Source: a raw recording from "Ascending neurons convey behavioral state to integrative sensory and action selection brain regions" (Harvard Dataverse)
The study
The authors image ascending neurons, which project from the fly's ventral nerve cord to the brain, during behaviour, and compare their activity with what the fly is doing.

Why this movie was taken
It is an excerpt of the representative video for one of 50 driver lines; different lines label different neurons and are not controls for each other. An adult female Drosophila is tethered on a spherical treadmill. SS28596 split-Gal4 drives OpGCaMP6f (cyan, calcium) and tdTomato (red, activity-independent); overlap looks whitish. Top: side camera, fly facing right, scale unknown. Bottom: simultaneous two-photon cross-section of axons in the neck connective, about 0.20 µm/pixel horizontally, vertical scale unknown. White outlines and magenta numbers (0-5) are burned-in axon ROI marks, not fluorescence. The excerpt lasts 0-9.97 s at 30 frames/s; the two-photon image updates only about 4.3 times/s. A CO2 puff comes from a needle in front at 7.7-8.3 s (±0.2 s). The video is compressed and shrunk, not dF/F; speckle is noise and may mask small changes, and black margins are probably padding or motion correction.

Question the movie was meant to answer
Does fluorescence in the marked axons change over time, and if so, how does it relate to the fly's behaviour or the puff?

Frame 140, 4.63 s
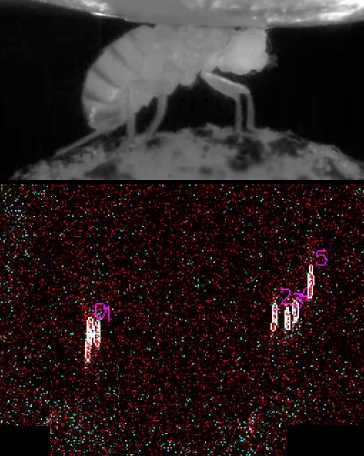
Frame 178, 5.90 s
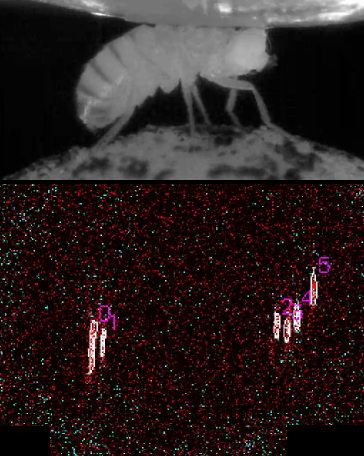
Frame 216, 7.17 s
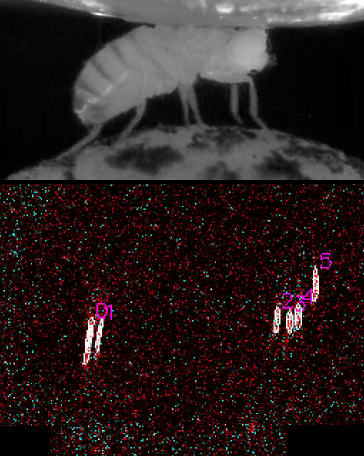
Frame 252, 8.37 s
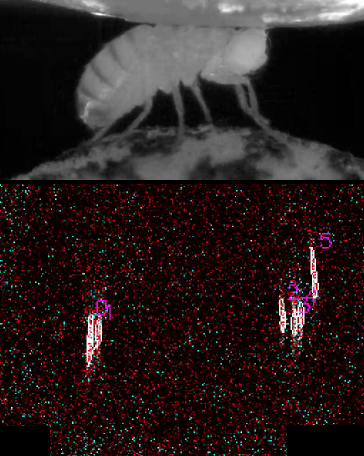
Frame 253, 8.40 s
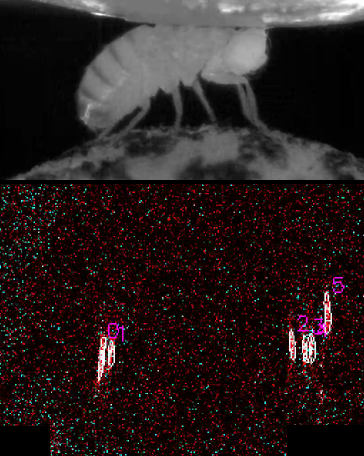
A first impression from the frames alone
Strongest candidate calcium rise appears on both sides in the most vigorous walking. Seen: in four successive samples (6.07-6.77 s) dense two-channel signal fills 0-1 and 3-4, and OpGCaMP6f specks also thicken outside the outlines, without a matching tdTomato rise beside 0-1. Around 0-1 it is back at rest at 7.00 s. The fly walks fast both backward and forward in this window, before the puff. Inference: the neurons are probably recruited by vigorous stepping, whatever its direction. Caution: the pairs are pressed together in exactly these samples, and the fall within one sample is fast for this indicator.

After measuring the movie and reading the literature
Nerve-fibre flash: not shown to be calcium
A bright flash in fly nerve fibres around fast walking is really in the movie, but on one side the activity-blind red dye brightens too and on the other the change is borderline, so a special calcium burst is not established.

What cannot be tested comes first: raw, unclipped images, a calcium-insensitive green control and a second movie of this line are unavailable. The claim therefore rests on one episode, 4 of 43 samples, in one fly.

The appearance is real. At 6.07-6.77 s the pairs 0-1 and 3-4 fill with dense white signal, and the footprint of 0-1 grows. That this is a calcium burst is not established. On the left, tdTomato brightens too: in a motion-tracked box, red and cyan each exceed the maximum of 12 other merged samples in 3 of 4 window samples, but their ratio does so in only 1 of 4. The red-bright interior also widens after outlines are eroded, so outline pixels are not the whole story. The reader's 'no red rise' holds only for the ring outside the outline.

On the right the evidence is mixed. Red is not significantly raised; the cyan core ratio is high (p=0.007 against merged samples), but the box ratio is borderline (p=0.06), as is a search over all four-sample walking runs (p=0.09; left 0.27).

My first explanation was crowding plus displacement. New tests weaken it. Displacement is unremarkable in two of the four samples and unrelated to ratio or red. Contact predicts ratio (rho 0.41 and 0.53) but not left red (0.06), and simulated merging shifts the ratio by only 0.005-0.012, although it cannot model overlap before display saturation. I therefore keep only a broader reading: mainly a two-channel optical or display effect, about 55%, mechanism untested; a true burst is about 30%.

Excerpting and processing matter: the window was chosen automatically from fluorescence traces, the display is compressed and saturated, and AxoID segments on the brighter of two channels. These could exaggerate the event.

Behaviour gives limited help. The 6.07 s sample follows near-stillness, and the fastest sample is 9.33 s. Backward and forward motion occur, but flow is unreliable at high speed. Recovery at 7.00 s is not complete in 0-1.

Weak walking-long calcium is plausible in 1 of 3 separable axons: axon 2 exceeds its resting median in 25 of 30 walking samples with flat red, while axons 0 and 5 do not differ from rest. There is only one rest-to-walk transition, so drift remains possible.

The nearest paper is the source, PMC10076225: most ascending neurons encode self-motion, some irrespective of kinematics; SS28596 is not named in its text. False two-channel signals from deformation are known (PMC9518861). Little is left as new.

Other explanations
1. A true discrete calcium burst at 6.07-6.77 s (about 30%). For: highest four-sample ratio run on both sides; 3-4 core excess (p=0.007 against merged); simulated merging too small; axon 0 still filled at 7.00 s. A calcium rise could also enlarge AxoID outlines and so add equal outline pixels to both channels. Against: left red interior also widens; ratio exceeds the merged maximum in only 1 of 4 samples per side; search p=0.27 and 0.09; left-right ratio correlation in walking 0.20 (p=0.27). Axons 2 and 5 show no clear extra rise (p=0.51, 0.08), but may be other cells.

2. Modest walking-long calcium, with no special burst (some such component about 60%; compatible with the best explanation). For: axon 2 midline cyan is above the rest median in 25 of 30 walking samples (88 against 129; p=0.008, about 0.023 after correction for three axons; circular-shift p=0.023, the smallest that 43 shifts allow), red unchanged (p=0.44). Separate axon 0 follows speed (rho 0.73, n=14). Against: axons 5 (p=0.24) and 0 (p=0.40) do not differ; 1 of 3 axons; one rest-to-walk transition, so slow drift is not excluded; box ratio does not follow speed within walking (rho 0.23, 0.15, n.s.).

3. Pure noise in the ratio (about 10%): few, saturated samples; the bright cores themselves are not noise.

4. Repeated or spliced frames (<2%): regular seven-frame updates. 5. Puff response (<2%): precedes the puff.

Explanations 2 and 'best' overlap; the others are alternatives.

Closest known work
PMC10076225 (opened; source, nearest): same preparation; many ANs encode walking, some irrespective of kinematics. Left as new: at most whether this line has a brief direction-independent burst, which these data do not establish.

PMC6197219 (opened): earlier connective imaging with GCaMP6s and tdTomato in the same kind of preparation; walking movement artefacts; locomotion-related activity of MANs, MDNs and DNa01. Differs: other cells.

PMC9518861 (opened): deformation and imperfect segmentation give false fluorescence changes in GCaMP and RFP. Same class of problem; differs: C. elegans.

PMC12214772 (search result, not opened): motion confounds in two-photon imaging of a moving animal.

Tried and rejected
Could not be run: raw-frame ratio before display clipping; a calcium-insensitive green control; a second SS28596 movie; separate direction dependence (too few fast samples).

Run and went against my first account: displacement as cause, contact as cause of left red, and simulated merging (the earlier left-only version, a check, stopped before its last two samples).

Other measures: eroded interior ratio (few pixels, red near saturation); halo (noisy, tied to the outline); core ratio (finds calcium in R70H06 and SS29893; favours 3-4 at p=0.007 but not 0-1 at p=0.17 against merged samples; often zero for narrow axons). Searches for the line, walking ANs (10, 26, 27), indicator kinetics (29) and motion artefact (33) did not show this episode.

